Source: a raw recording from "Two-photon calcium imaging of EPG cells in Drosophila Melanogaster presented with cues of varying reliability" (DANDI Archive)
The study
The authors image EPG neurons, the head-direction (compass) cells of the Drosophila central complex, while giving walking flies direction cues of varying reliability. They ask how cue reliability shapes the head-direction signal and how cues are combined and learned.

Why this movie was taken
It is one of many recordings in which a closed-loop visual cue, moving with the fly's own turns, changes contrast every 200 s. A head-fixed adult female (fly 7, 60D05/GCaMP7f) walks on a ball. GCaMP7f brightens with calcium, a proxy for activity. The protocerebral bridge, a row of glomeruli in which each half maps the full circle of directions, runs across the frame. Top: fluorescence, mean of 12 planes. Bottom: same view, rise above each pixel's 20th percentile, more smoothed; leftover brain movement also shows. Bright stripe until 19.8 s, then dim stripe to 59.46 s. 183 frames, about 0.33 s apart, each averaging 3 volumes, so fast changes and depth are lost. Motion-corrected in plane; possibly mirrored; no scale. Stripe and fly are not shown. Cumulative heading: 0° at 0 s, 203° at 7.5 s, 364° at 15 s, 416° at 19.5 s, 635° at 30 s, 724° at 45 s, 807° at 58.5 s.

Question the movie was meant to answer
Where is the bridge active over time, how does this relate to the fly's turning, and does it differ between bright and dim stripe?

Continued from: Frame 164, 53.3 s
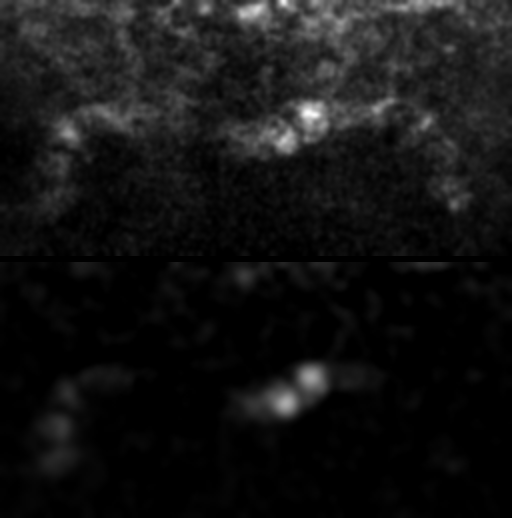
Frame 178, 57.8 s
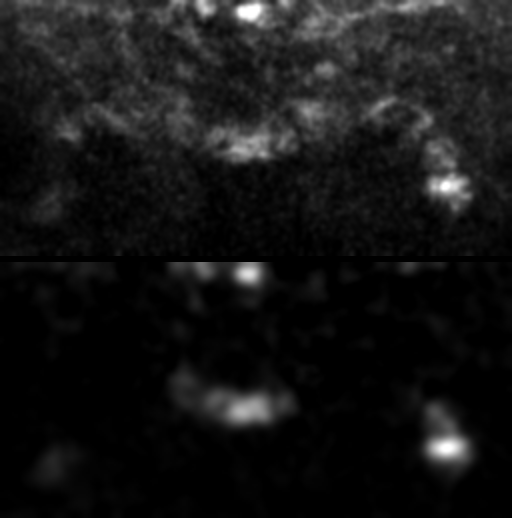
The compass makes two partial moves toward the end of its map, slips back after each, and then wraps in one fast step. At 54.9 and 56.2 s, EPG axons in the sixth glomerulus from the lateral tip dim, the midline side strengthens and that tip lights faintly. At 55.5 s and again by 56.8–57.2 s the sixth recovers and the tip fades, so these are real swings rather than a slow drift. Between 57.2 and 57.8 s the sixth falls nearly silent, activity reaches across the midline, and the tip becomes the peak, with its inner neighbour faintly active.

The swings come while sampled heading stays within 724–744°, and the bump already leads the fly by about 45–60° at 55.5–57.0 s. The final step of about 75° accompanies a turn from 742° at 57.0 s to 807° at 58.5 s, so the predicted wrap happens. The peak, however, lies about three glomeruli past its start, roughly 145°, against 87° expected. The compass still follows turns after nearly 40 s of dim stripe, but its offset has drifted by more than one glomerulus. PEN drive probably powers the final step, with the dim cue possibly contributing. The tip is active again, though about a fifth less strongly than at the first wrap.

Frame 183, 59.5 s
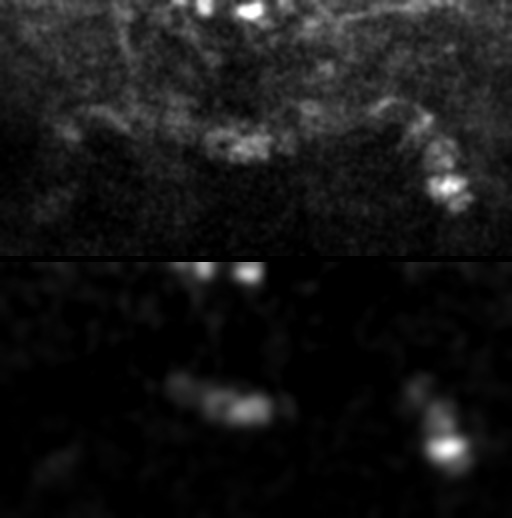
The compass stays past its wrap and creeps forward, more slowly than in the step before. EPG axons at the lateral tip remain the peak, while the second glomerulus strengthens slightly and a third becomes faintly active from 59.1 s. In the other half, the medial group persists and the old lateral-tip signal fades almost completely. The net shift is about a quarter of a glomerulus. Both copies dip slightly by 59.1 s and partly recover, so this is no sustained loss of drive.

Unlike the two earlier attempts, the bump does not slip back. At 58.5 s it leads the predicted 87° by about one and a half glomeruli on an even count, or about one compared with earlier passes through the same glomeruli. That makes a brief overshoot less likely and modest drift more likely.

Across the recording, the bump follows turning under both stripes, but less tightly under the dim one: its offset from heading scatters by about 13° before dimming and about 28° after. The bump also averages about a quarter weaker and somewhat broader after dimming, though with no step at the switch and large swings. Bleaching is too small to account for all of this, and average turning speed is alike in both periods. One switch in one fly, without walking speed, still cannot prove that dimming is the cause.

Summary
EPG neurons hold the fly's heading as one activity bump on the ellipsoid body ring. Their axons copy it into each half of the bridge [PMC9477501], and the two copies moved together throughout. In other work, recurrent excitation sustains the bump, PEN input shifts it during turns and ring neurons tie it to vision.

Under the bright stripe, the bump wrapped around its map at about 4 s, advanced with pauses and reversals, and regained its starting glomeruli by 13.7–16.0 s. It partly wrapped at 18.6–18.9 s, then slipped back before dimming at 19.8 s. Dimming caused no immediate visible change. The bump wrapped by 21.9 s, faded in both halves from about 24 to 26.8 s, then re-formed farther along by 28.1 s during a fast turn. It held through a 54° turn back and forth at 28.5–33 s, swung around one heading until 44 s, and neared its start again at 44.8 s. It weakened and slipped at 48–49 s. After two failed attempts it wrapped at 57.8 s and stayed past the wrap to the end.

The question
Largely answered for this fly. The bridge is active in two matched groups of about two to four glomeruli, which circle the map as the fly turns. With the bright stripe the bump stayed near heading, with a scatter of about 13°. With the dim stripe it still followed turns, but the scatter roughly doubled to about 28°: it led by about 65° at 31.5 s, agreed at 45 s, fell about 40° behind at 49.5 s and led by about 65° at 58.5 s. The bump was also on average about a quarter weaker and somewhat broader, including when the same headings are compared. This was not a step at the switch, and activity was strong again at 28–33 s. Bleaching of about 10% and turning speed (21 and 20° per second) do not explain it. In other flies of the same study the scatter was 10–34° with a bright stripe and 80° or more in darkness, the bump weakened from bright to dark in two, and it strengthened from dark to bright in one. The dim-stripe changes fit a weaker visual tether, but one switch, heading sampled every 1.5 s and unknown walking speed leave behaviour as an alternative.

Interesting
1. Bump strength and width changed together: when weak (26.1, 48.4–49.7 s) the bump was also broad, and the 28.1 s recovery came with the fastest turn. Reduced drive, from movement or vision, could do both. Fairly sure of the changes, unsure of the cause, and background inflates the width of a weak bump. Test: fit amplitude and width against ball speed over many contrast switches.

2. Two presumed cell bodies are bright when the bump is near one lateral tip (4.9, 23.5, 59.5 s) and dim when it is elsewhere (0.0, 33.0 s). They may be EPG somata tuned to those headings. Fairly sure of the pattern, less of identity, since they lie at the image edge and movement in depth is not excluded. Test: trace neurites after photoactivation and image somata with a static marker.

3. One half looks brighter near the map's ends (17.0, 59.5 s), but the other half's outer glomeruli rest at less than a third of its fluorescence. Relative to rest the copies are similar at most headings (0.0, 7.2, 33.0 s). Uneven expression or depth sampling probably explains most of it. Moderate certainty. Test: normalise to a co-expressed static fluorophore.

